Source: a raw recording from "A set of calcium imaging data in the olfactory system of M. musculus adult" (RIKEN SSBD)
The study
Two-photon GCaMP imaging in living mice of sensory neuron cell bodies, their axon terminals in glomeruli, and mitral/tufted cells. The collection compares activity during nasal airflow (natural breathing, artificial sniffing or continuous flow) and during odors at several dilutions.

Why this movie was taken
One trial of many, in a tracheotomized mouse expressing GCaMP3 (brighter when calcium rises) in olfactory bulb mitral/tufted cells, inferred to be dendrites in glomeruli. Odor: acetophenone 1:100 (inferred from the label) for 12 s, with artificial sniffing, one cycle per 0.6 s (inferred). Stimulus and sniff times were not recorded; odor onset near 55 s is inferred from other sampled trials, so offset would be near 67 s. Both panels show the same 465 x 24 µm strip, 0.66 µm per pixel. Top: gray fluorescence, fixed contrast. Bottom: dF/F against the 48-53 s mean, 4 µm blur: black no change, red +30%, yellow +80%, white +150% or more, blue -25%, cyan -50%. 259 frames, 0.108 s apart, each averaging 3 scans, cover 48.0-75.9 s of an 81 s recording. No motion or bleaching correction, so shifts can mimic signal.

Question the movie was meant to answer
Does fluorescence change along the strip around the odor period, where, when and in which direction, and does any change follow the sniff cycle?

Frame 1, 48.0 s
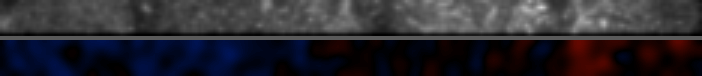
Mitral and tufted cells, the output neurons of the olfactory bulb, each send an apical dendrite whose tuft ends in a single glomerulus, where axons of sensory neurons expressing the same odorant receptor release glutamate onto it. Periglomerular and other local interneurons shape that drive, partly through GABA, so an odor can excite some glomeruli and suppress others. Depolarization and spiking admit calcium into the tufts, and GCaMP3 brightens, smoothing fast events over a few hundred milliseconds. Airflow alone can drive this circuit: in other work, nasal airflow without added odor activated sensory axons in about half of glomeruli (PMC13116878). Here the tracheotomy separates nasal flow from breathing, so artificial sniffs can deliver acetophenone at a set rhythm.

The strip shows granular, labelled neuropil broken by dimmer gaps, in patches roughly 90 to 150 µm long, a plausible size for neighbouring glomeruli, though the borders are uncertain. About 7 s before the inferred odor onset, the tufts appear to be in their resting, sniff-driven state. Calcium signal sits a few percent below its baseline mean across much of one half of the strip, and about 10% above it beside the gap near the opposite end. This frame belongs to the baseline window, so these are probably ongoing fluctuations, sniff phase or small tissue shifts; one frame cannot separate them.

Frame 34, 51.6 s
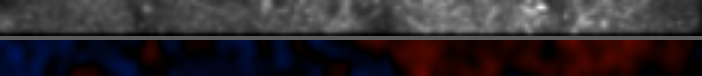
The bright-neuropil glomerulus is already being driven on each sniff, before any odor. Its tufts rise to a few percent above baseline at 48.5, 49.2, 49.7, 50.4, 50.8 and 51.6 s and dip below it between, a swing of about 4% either way at the inferred 0.6 s period. The regularity fits airflow-evoked firing of sensory neurons, since many receptors also confer mechanical sensitivity in other work, though breathing-independent tissue movement at the same rate has to be considered. The rhythm is confined to this patch and the neuropil pattern stays in place, which argues against movement.

The other glomeruli fluctuate without a clear sniff rhythm. Far-end tufts fall from their early rise to slightly below baseline within about 0.3 s, stay low until about 50 s, then swell to 5-10% above it at 50.8-51.6 s, with about 15% in the bright process beside the gap. Such slow, patch-wide events fit shared spontaneous bursting of sister tufts, which receive common input and are electrically coupled in other work. The outermost and middle tufts wander by only a few percent. Glomeruli with different receptors therefore seem to differ in how strongly airflow alone drives them.

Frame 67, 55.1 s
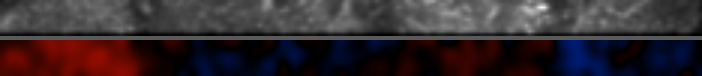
Sister mitral/tufted tufts in one glomerulus have probably just begun to respond to acetophenone. The outermost patch is still at baseline at 55.0 s, then brightens by roughly 15% along about 90 µm by 55.1 s. The rise stops at a dim gap, and the next patch stays near baseline, as expected if a single glomerulus receives input from one receptor type. Odor-activated sensory axons would release glutamate there, depolarizing the tufts and letting calcium in. A rise within about 0.1 s fits fast synaptic drive reported by GCaMP3.

The timing matches the inferred onset, and this glomerulus had not moved more than about 5% before, but one frame could still be a burst until it persists. The bright-neuropil glomerulus keeps its sniff-timed pulses, at 52.1, 52.8, 53.3, 54.0 and 54.5 s and again up slightly at 55.1 s, so airflow drive continues up to onset. The process beside the far-end gap sinks to about 9% below baseline over the last 0.6 s, but it dipped as far at 49.5 and 53.0 s, so odor-evoked inhibition cannot be claimed.

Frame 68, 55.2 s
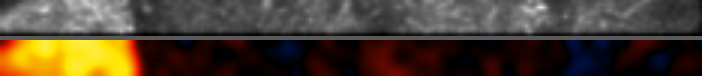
The sister tufts of the outermost glomerulus are now strongly and synchronously activated, most likely by the first odor-laden sniff. Their GCaMP3 signal climbs from about 15% to roughly 80% above baseline in a single 0.1 s step, well beyond the earlier spontaneous swings, so 55.1 s was probably the foot of this response. The granular neuropil brightens in place, which argues against tissue shift.

Nearly the whole patch rises together and stops sharply at the dim gap. That fits a shared volley of sensory-axon glutamate, probably amplified by external tufted cells and by glutamate spillover and electrical coupling among tufts, with spiking and dendritic calcium channels bringing in calcium.

The other patches stay near baseline, and the dip toward the far end weakens, so no lateral suppression is evident yet. A large spontaneous burst remains possible, and whether the response follows each sniff needs later cycles.

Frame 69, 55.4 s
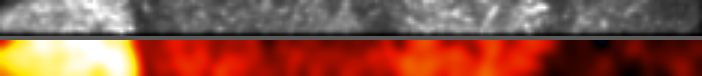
Acetophenone drive now appears to recruit every glomerulus in the strip, with a lag of roughly 0.1 s behind the first. Tufts in the outermost glomerulus keep loading with calcium, reaching about 100-150% above baseline. The middle patches, flat at 55.2 s, rise together to roughly 20-30%, and the patch of bright neuropil beyond them reaches about 35%. Far-end tufts climb too, but weakly, from a few percent below baseline to about 10% above it.

So the odor response is not confined to one glomerulus, as it seemed at onset. At 1:100, acetophenone probably also activates receptors with lower affinity, whose sensory axons would reach effective drive later and more weakly. Airflow-driven input or lateral excitation could contribute too. The staggered start and the more than tenfold range in size argue against a field-wide brightness artifact. Thin, streak-like processes stand out more in the brighter patch, probably dendrites filling with calcium, though a slight focus shift could add to this. No suppression below baseline accompanies the spread.

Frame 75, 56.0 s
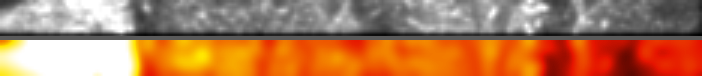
The glomeruli now follow separate time courses, as expected if acetophenone drives the bulb in sniff-timed volleys. Tufts in the outermost glomerulus peak near 55.5 s, sag slightly, then load with calcium again from 55.8 s, exceeding 150% above baseline across most of the patch by 56.0 s. This second surge comes roughly 0.6 s after the first, as the inferred cycle predicts, though two pulses do not establish locking.

The middle and bright-neuropil patches peak together at 55.6-55.7 s, about 0.2 s after the outermost tufts, at roughly 70-95%, then fall to about 50-60%. Their input has probably waned, with calcium extrusion and perhaps periglomerular GABA release shaping the fall, while GCaMP3 smooths it. Their later start suggests their next volley may also lag.

Far-end tufts answer the first volley weakly, reaching about 15-20% at 55.5-55.6 s, fall back to about 10% at 55.7 s, then reach 25-35% at 56.0 s, with about 40% in the bright process beside the gap. They move in step with the outermost tufts, so they probably joined on the first sniff and strengthened on the second. Opposite changes in different patches argue against a uniform focus shift.

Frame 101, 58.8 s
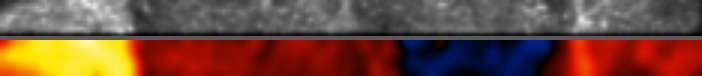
Acetophenone has turned the bright-neuropil glomerulus from excitation to suppression while other glomeruli stay active. Its tufts give one further, smaller volley at 56.2 s, about 55% above baseline, then fall to zero by 57.2 s and sit about 6% below from 57.6 to 58.8 s. Periglomerular and short-axon cells recruited by odor are probably inhibiting the tufts or their sensory terminals; in awake mice, stronger excitation of some glomeruli goes with stronger suppression of others (PMC11908152). Because this glomerulus was pulsing with airflow before odor, losing that drive could by itself lower calcium below the baseline mean.

The suppression stops at the patch's borders, which argues against bleaching or a uniform focus shift. The other glomeruli pulse about every 0.6 s. Outermost tufts peak at 57.2, 57.8 and 58.4 s, with troughs deepening from about 120% to 80%. Middle tufts nearest them peak about 0.25 s later, at 56.3, 56.9, 57.5 and 58.2 s, each volley smaller, from about 80% to 30%, so receptor adaptation or growing inhibition probably weakens them. Far-end tufts build to 35-40%, and the bright process beside the gap to about 60% by 57.8 s, in step with the outermost tufts.

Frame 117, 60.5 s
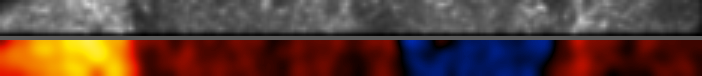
Sister tufts in the outermost and far-end glomeruli are being driven rhythmically, very probably once per artificial sniff. Their calcium peaks together at 59.0, 59.6 and 60.2 s and falls between, at the inferred 0.6 s period. Each inhalation probably delivers an acetophenone volley, then calcium extrusion lowers the signal before the next. The outermost tufts swing between roughly 70% and 120% above baseline, so incomplete clearance leaves a raised floor. Far-end tufts reach about 25-30% and fall to about 10% by 60.5 s, while both sets of peaks and troughs sink, perhaps through adaptation or growing inhibition.

The middle tufts drift down to about 10-15%, but on top of that they pulse by about 3% either way, peaking at 59.3, 59.8 and 60.4 s, roughly 0.25 s after the outermost tufts. The suppressed glomerulus sinks to about 9% below baseline and keeps only a trace of rhythm, about 1% either way against 4% before odor. Airflow-driven firing therefore seems almost, but not fully, silenced, which fits inhibition below spike threshold. Different phases in different patches argue against sniff-linked movement of the whole field.

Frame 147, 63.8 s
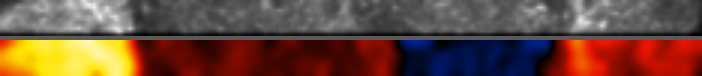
The outermost and far-end glomeruli keep filling and emptying with calcium on every sniff, now about 8 s into the inferred odor period. Calcium in the outermost tufts peaks at 60.7, 61.4, 62.0, 62.6, 63.1 and 63.7 s, with the peaks easing only from about 107% to 95% above baseline and troughs near 55-65%. Drive is thus sustained with slow adaptation and no facilitation.

The far-end drive instead weakens and then recovers. Its tufts peak at only 15-20% through 63.2 s, down from about 30% at 59.6 s, then reach 24% and still rising at 63.8 s; the bright process beside the gap goes from peaks of 33-39% to above 40%. The outermost peaks do not change in the same way, so odor delivery is unlikely to explain this, and local inhibition or shifting excitability of these cells is more likely.

Middle tufts pulse between about 10% and 20%, still about 0.25 s behind the outermost tufts, as weaker input reaching threshold later or release from inhibition could produce. The neighbouring glomerulus stays 5-10% below baseline, so its inhibition or lost background drive probably persists across sniffs.

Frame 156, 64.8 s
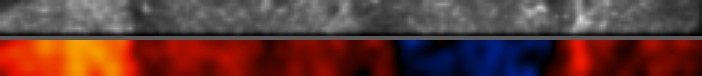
The middle glomeruli continue to be driven on each sniff, but later in the cycle than their neighbours. Their tufts rise from about 12% to 22% above baseline at 64.0 s, sink back to 15% by 64.2 s and rise again to about 20% at 64.6 s. The outermost tufts peak near 63.8 and 64.4 s, so the middle tufts rise while those are falling. Weaker acetophenone input that reaches threshold later in each sniff could explain a lag of roughly 0.25 s, as could release from inhibition driven by the stronger glomeruli. This opposite timing argues against uniform brightness changes.

The outermost tufts clear nearly half their calcium signal in 0.2-0.3 s and reload by 64.4 s. Far-end tufts regain strength, reaching about 30% at 63.9 s, with about 50% in the bright process beside the gap at 63.9 and 64.4 s, well above the peaks of the preceding seconds. The suppressed glomerulus stays 6-8% below baseline, with only a trace of sniff modulation.

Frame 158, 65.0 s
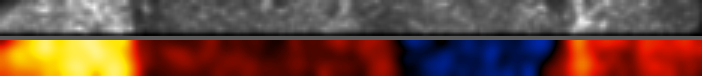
The next sniff-timed volley is reaching the outermost and far-end glomeruli, about 0.6 s after their 64.4 s peak. Outermost tufts refill fastest, from about 50% above baseline at 64.7 s to 75% in 0.1 s and roughly 90% by 65.0 s. At the far end, calcium in the bright process beside the gap climbs from about 25% to 45%, and the surrounding tufts from 10-13% to about 25%, most of it in the last 0.1 s. Averaged over the odor period, the far end trails the outermost tufts by only 0.03-0.05 s, which fits weaker acetophenone drive taking slightly longer to reach firing threshold. The process may be a thick dendrite with stronger calcium entry.

The middle tufts slip from about 20% to 14% as their neighbours load, again in opposite phase, supporting a later volley or inhibition by stronger glomeruli. The suppressed glomerulus stays about 8% below baseline, so this volley has not visibly overcome its inhibition or lost drive.

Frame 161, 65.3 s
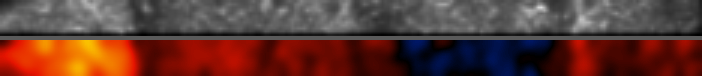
The outermost and far-end glomeruli are now between volleys, and their tufts clear calcium faster than it enters. Outermost tufts fall from about 90% above baseline to just under 50% within 0.3 s. Far-end tufts drop from about 25% to 10-13%, and the bright process beside the gap from 45% to 20%. Sensory glutamate release has probably waned between inhalations, while feedback GABA may cut the burst short and pumps extrude calcium. Because GCaMP3 itself decays slowly, spiking probably ended before the signal bottoms out.

Middle tufts rise instead, from about 14% to 19% at 65.3 s, after similar rises at 64.0 and 64.6 s, so their later, sniff-timed response continues, whether from delayed input or release from inhibition. The suppressed glomerulus lifts slightly in the same late phase, from about 8% to 4% below baseline. Such small lifts recur at about the same point in the cycle during odor, so a remnant of its own sniff-driven input probably still gets through the suppression.

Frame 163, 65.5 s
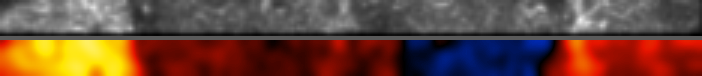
The next sniff-timed volley has reached the outermost and far-end glomeruli, so acetophenone drive has followed the inferred 0.6 s sniff rhythm on every cycle since onset. Outermost tufts bottom out at about 50% above baseline at 65.4 s, then jump to nearly 80% within 0.1 s. Calcium loads abruptly but clears over 0.3-0.4 s, as expected for a synchronous glutamate volley followed by slower extrusion and GCaMP3 decay.

Far-end tufts jump in the same step, from about 12% to 21%, and the bright process beside the gap doubles from about 20% to 40%. Their small mean lag behind the outermost tufts is shorter than one frame, so it cannot be seen in a single volley.

Middle tufts slip again, from about 19% to 14%, keeping their opposite phase. The suppressed glomerulus sinks with them, from about 4% to 8% below baseline, as the weak remnant of its sniff drive passes or stronger neighbours recruit inhibition. Its continued suppression beside rising tufts argues against a uniform focus shift.

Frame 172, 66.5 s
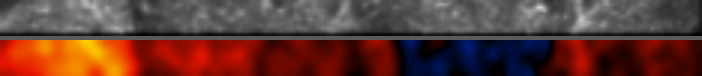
The outermost and far-end glomeruli complete one sniff-timed response and receive another, so acetophenone is probably still arriving. Outermost tufts clear calcium to just under 50% above baseline by 65.9 s, reload to 90% by 66.1 s, then fall to 50% again, showing no loss of peak drive over these volleys. Far-end tufts reach about 25-28% at 65.6 s but only 20-22% on the next volley, and the bright process beside the gap goes from 53% to 40%. Their weaker input may be closer to spike threshold, so slight adaptation or inhibition could shrink the burst; one smaller cycle does not establish a decline.

The middle tufts beside the outermost glomerulus rise as their neighbours fall, to about 18% at 65.8-65.9 s and 22% at 66.4-66.5 s, as expected of late-phase firing. The rest of the middle stretch does the same more weakly, between about 11% and 14%. A strip in the dim gap before the suppressed glomerulus instead pulses in step with the outermost tufts, so it probably holds tufts of another glomerulus. The suppressed glomerulus stays 4-8% below baseline, with slight lifts in the late phase.

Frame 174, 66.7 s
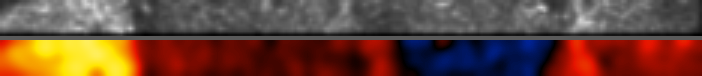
The outermost and far-end glomeruli receive another sniff-timed volley just before the inferred odor offset, so acetophenone is probably still reaching the sensory neurons. Outermost tufts hold at about 50% above baseline through 66.6 s, then load to roughly 80% in one 0.1 s step, again the abrupt entry expected from synchronous glutamate release.

Far-end tufts recover from about 10% to 17-20%, and the bright process beside the gap from 20% to about 30%, at a stage when they are still loading, so this frame cannot yet tell whether their drive is declining. They rise nearly together with the outermost tufts, as in other cycles.

Middle tufts next to the outermost glomerulus stay near 20% through 66.6 s, then fall to about 15% as their neighbour loads, another cycle of opposite phase. Their late burst has probably ended; inhibition from the stronger glomerulus could help stop calcium entry, but extrusion must remove it. The suppressed glomerulus stays 4-7% below baseline, its inhibition or lost drive apparently unrelieved.

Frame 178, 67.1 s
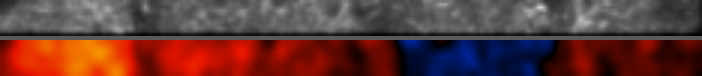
The middle tufts beside the outermost glomerulus now fire their late, sniff-timed burst as the stronger glomeruli finish theirs. Their calcium starts climbing at 66.9 s, from about 10-15% to roughly 30% above baseline by 67.1 s, among their clearest rises since the initial response. It builds over 0.2-0.3 s, unlike the 0.1 s jump in the outermost tufts, as expected if weaker acetophenone input brings sister cells to threshold less synchronously. The rise begins while outermost calcium is still near its peak, which favours delayed excitation over simple release from inhibition, though calcium outlasts spiking, so release remains possible.

Outermost tufts peak near 66.8 s at about 90-120%, then clear to 40-60%. Far-end tufts fall from about 25-30% to 10%, as their volley ends and extrusion takes over. The suppressed glomerulus stays about 10% below baseline.

This decline matches earlier troughs, so it cannot yet be read as odor offset; a missing volley near 67.3 s would be better evidence.

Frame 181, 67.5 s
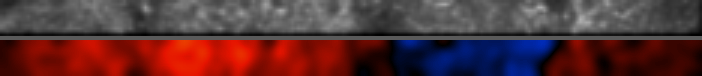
The strongest odor drive has probably stopped: the outermost glomerulus misses the volley due around 67.3-67.4 s. Its sister tufts keep clearing calcium, from roughly 45% above baseline at 67.1 s to about 25% at 67.4 s and below 20% at 67.5 s, below every earlier trough. Without another glutamate volley, extrusion and GCaMP3 decay run on unopposed. Far-end tufts sink to about 7-8% without reloading. This fits acetophenone offset near 67 s, though a paused sniff could look the same.

The middle tufts nearest the outermost glomerulus instead hold their calcium, at about 30%, where earlier late bursts fell as their neighbour reloaded. Their persistence without that reload strengthens the case for release from inhibition, which I ranked below delayed excitation at 67.1 s; lingering weak input or an off-response remains possible. The suppressed glomerulus stays about 9% below baseline, slightly lower than in the last odor cycles, so its inhibition or lost drive has not yet lifted.

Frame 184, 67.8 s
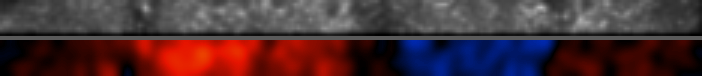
Acetophenone drive to the outermost glomerulus appears to have ended, and its tufts are clearing the last of their calcium. Their GCaMP3 signal falls from below 20% to about 6% above baseline by 67.8 s, and no volley arrives late. Far-end tufts also sink to about 5%. The fall slows as it nears baseline, as expected when extrusion runs without new entry.

The middle tufts nearest the outermost glomerulus hold at about 30%. Slow GCaMP3 decay alone cannot explain this, because the outermost tufts lost about half their signal in 0.2-0.3 s during odor. Calcium is therefore probably still entering, through release from inhibition, lingering weak input or an off-response; some neurons around glomeruli do respond to odor offset in other work (PMC3578271).

The suppressed glomerulus sits about 10% below baseline, a little lower than during odor, although the excited glomeruli on both sides have gone quiet. That weakens ongoing inhibition from them as the sole cause; long-lasting GABA action, the active middle tufts or lost airflow drive could maintain it.

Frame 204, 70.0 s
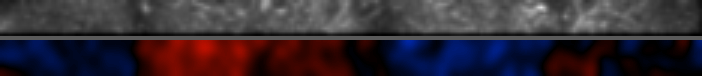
With the odor drive gone, the outermost glomerulus moves from excitation into a weak after-suppression. Its tufts reach baseline by about 68.2 s, then sit about 3-5% below it through 70.0 s, with no returning volley. Adapted sensory neurons may respond less to airflow, or lingering GABA and calcium-activated potassium currents may quiet the tufts. The same undershoot follows odor in three sister trials, and this patch regains its brightness relative to the far end before the next one, so lasting bleaching is an unlikely cause.

The middle tufts nearest it wane much more slowly, from about 30% to 21-25%, then to 15-19% by 70.0 s. Small rises at 68.6, 69.1 and 69.6 s hint at sniff-driven input, but are too weak to establish locking.

The suppressed glomerulus first sinks further, to about 12% below baseline at 68.1 s, its lowest point, and then lifts slowly to 4-7% below by 70.0 s. Faint 0.6 s pulses continue in it, so the sniffing probably goes on, which makes odor offset a better reading of the missed volley than a paused sniff. Slow GABA decay or recovering sensory neurons could set this pace.

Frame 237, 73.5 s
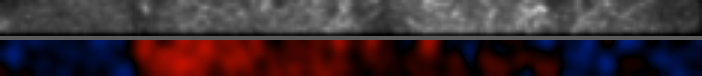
The suppressed glomerulus is released, and its sniff-timed pulses return. Its tufts climb gradually from 5-8% below baseline near 70.5 s to baseline by 71.2 s, then pulse at 71.9, 72.6 and 73.1 s, with peaks of about 4-10% and dips to about baseline between. The interval, 0.6 s, and the swing, about 4% either way, match the rhythm it had before odor, so airflow-driven input has probably regained access to these tufts. Recovery some 4 s after the inferred odor offset fits slow decay of GABA action or recovery of the sensory neurons, and argues against bleaching as the cause of the dip. There is no strong rebound burst.

The middle tufts nearest the outermost glomerulus otherwise stay near 16-20%, with brief rises to 30% at 71.2 s and 25% at 72.5 s, shared weakly by their middle neighbours. These come about 1.3 s apart and probably reflect intermittent bursts on a persistent, slowly fading drive. Because suppression lifts while these tufts stay active, they are unlikely to have maintained it alone.

The outermost tufts stay about 5% below baseline and far-end tufts near or slightly below it, with no sniff-timed volleys approaching those during odor.

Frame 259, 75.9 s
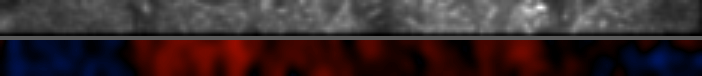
The formerly suppressed glomerulus has regained its sniff-timed activity, which fits restored airflow-driven input. Its tufts pulse at 73.8, 74.3, 74.9 and 75.5 s, one inferred 0.6 s sniff cycle apart, reaching about 9-14% above baseline and falling to 1-4% between. The rhythm stops at the patch's borders, arguing for shared sister-tuft drive over a field-wide focus change. The swing resembles its pre-odor behavior, but the mean now sits a few percent above baseline and is still rising, so excitability may overshoot slightly after suppression.

Far-end tufts rise separately, to about 5-8% at 74.7 s, with 13% in the bright process beside the gap, then return near baseline, as in their spontaneous swell before odor. The middle tufts nearest the outermost glomerulus decline from about 18-23% to 13%, still raised almost 9 s after the inferred offset; lasting excitability or continued input could explain this, and its repeat in sister trials makes chance drift unlikely. The outermost tufts stay about 4% below baseline, probably from adaptation or lingering inhibition. Recovery is therefore glomerulus-specific and incomplete.

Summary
Mitral and tufted cell tufts in each glomerulus share glutamate input from one receptor type, while local interneurons shape their output. Before odor, the bright-neuropil glomerulus already pulsed every 0.6 s, probably with airflow, while others wandered irregularly. At 55.1-55.2 s the outermost glomerulus activated abruptly, probably as acetophenone arrived, and all others joined by about 55.4 s, the far end weakly. By 56.0 s nearly the whole strip was raised, the outermost tufts beyond 150% above baseline.

The pattern then sharpened. The bright-neuropil glomerulus fell to baseline by 57.2 s and stayed 4-10% below it, its pulses nearly lost, probably through inhibition or lost background drive. Outermost and far-end tufts pulsed every 0.6 s, and middle tufts about 0.25 s later in each cycle. The outermost peaks declined slowly, from beyond 150% to about 90%. The volley due near 67.3 s failed, and outermost calcium drained to baseline by about 68.2 s, then slightly below. The suppressed glomerulus sank to its lowest, about -12%, at 68.1 s, recovered by 71.2 s and resumed pulsing, whereas nearby middle tufts were still raised at 75.9 s.

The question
The movie answers most of this. Fluorescence clearly changes around the inferred odor period, differently in each glomerulus. It rises strongly in the outermost patch (55.1-67 s) and modestly at the far end. The middle rises early, then stays weakly raised, and the bright-neuropil patch rises briefly before falling below baseline. Frames at 56.0, 65.0 and 67.1 s show this, with sharp borders, opposite signs and negligible sideways drift, so uniform motion or focus shift is unlikely. Three sister trials repeat the pattern. Percentages are underestimates, because detector offset was not subtracted.

A 0.60 s rhythm is clear throughout the odor in the outermost, far-end and middle tufts, with fixed lags between them. Outside odor it is clear only in the bright-neuropil glomerulus, before 55 s and after about 71 s. Its match to the inferred cycle makes sniff following very likely. Without sniff and valve records, absolute phase and true odor latency cannot be fixed.

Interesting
1. The glomerulus with the clearest airflow rhythm switches from excitation to suppression within about 2 s, nearly loses that rhythm, and recovers it only about 4 s after inferred offset. Odor could thus replace a mechanical signal with silence. The switch is certain; its cause, GABA action or weakened sensory input, is not. GABA receptor blockers, and imaging sensory terminals in the same glomerulus, would separate these.

2. Middle tufts fire about 0.25 s after the outermost ones, then hold their calcium when those volleys stop. This could mean release from inhibition, or delayed weak input with an off-response. The lag is firm, repeating in sister trials; the cause is open. Changing concentration, and silencing the outermost glomerulus's input, would test it.

3. Outermost tufts end about 4-5% below baseline, without odor-like volleys. Sensory adaptation or lasting inhibition could explain this; in other work, glomerular responses stay reduced for minutes after a 30 s odor through peripheral adaptation (PMC4585128). The undershoot repeats in sister trials, and the patch recovers between them relative to the far end, so lasting bleaching is unlikely. This glomerulus had no clear airflow rhythm beforehand, so what drive it loses is unknown. Blank trials and test sniffs at increasing delays would help.

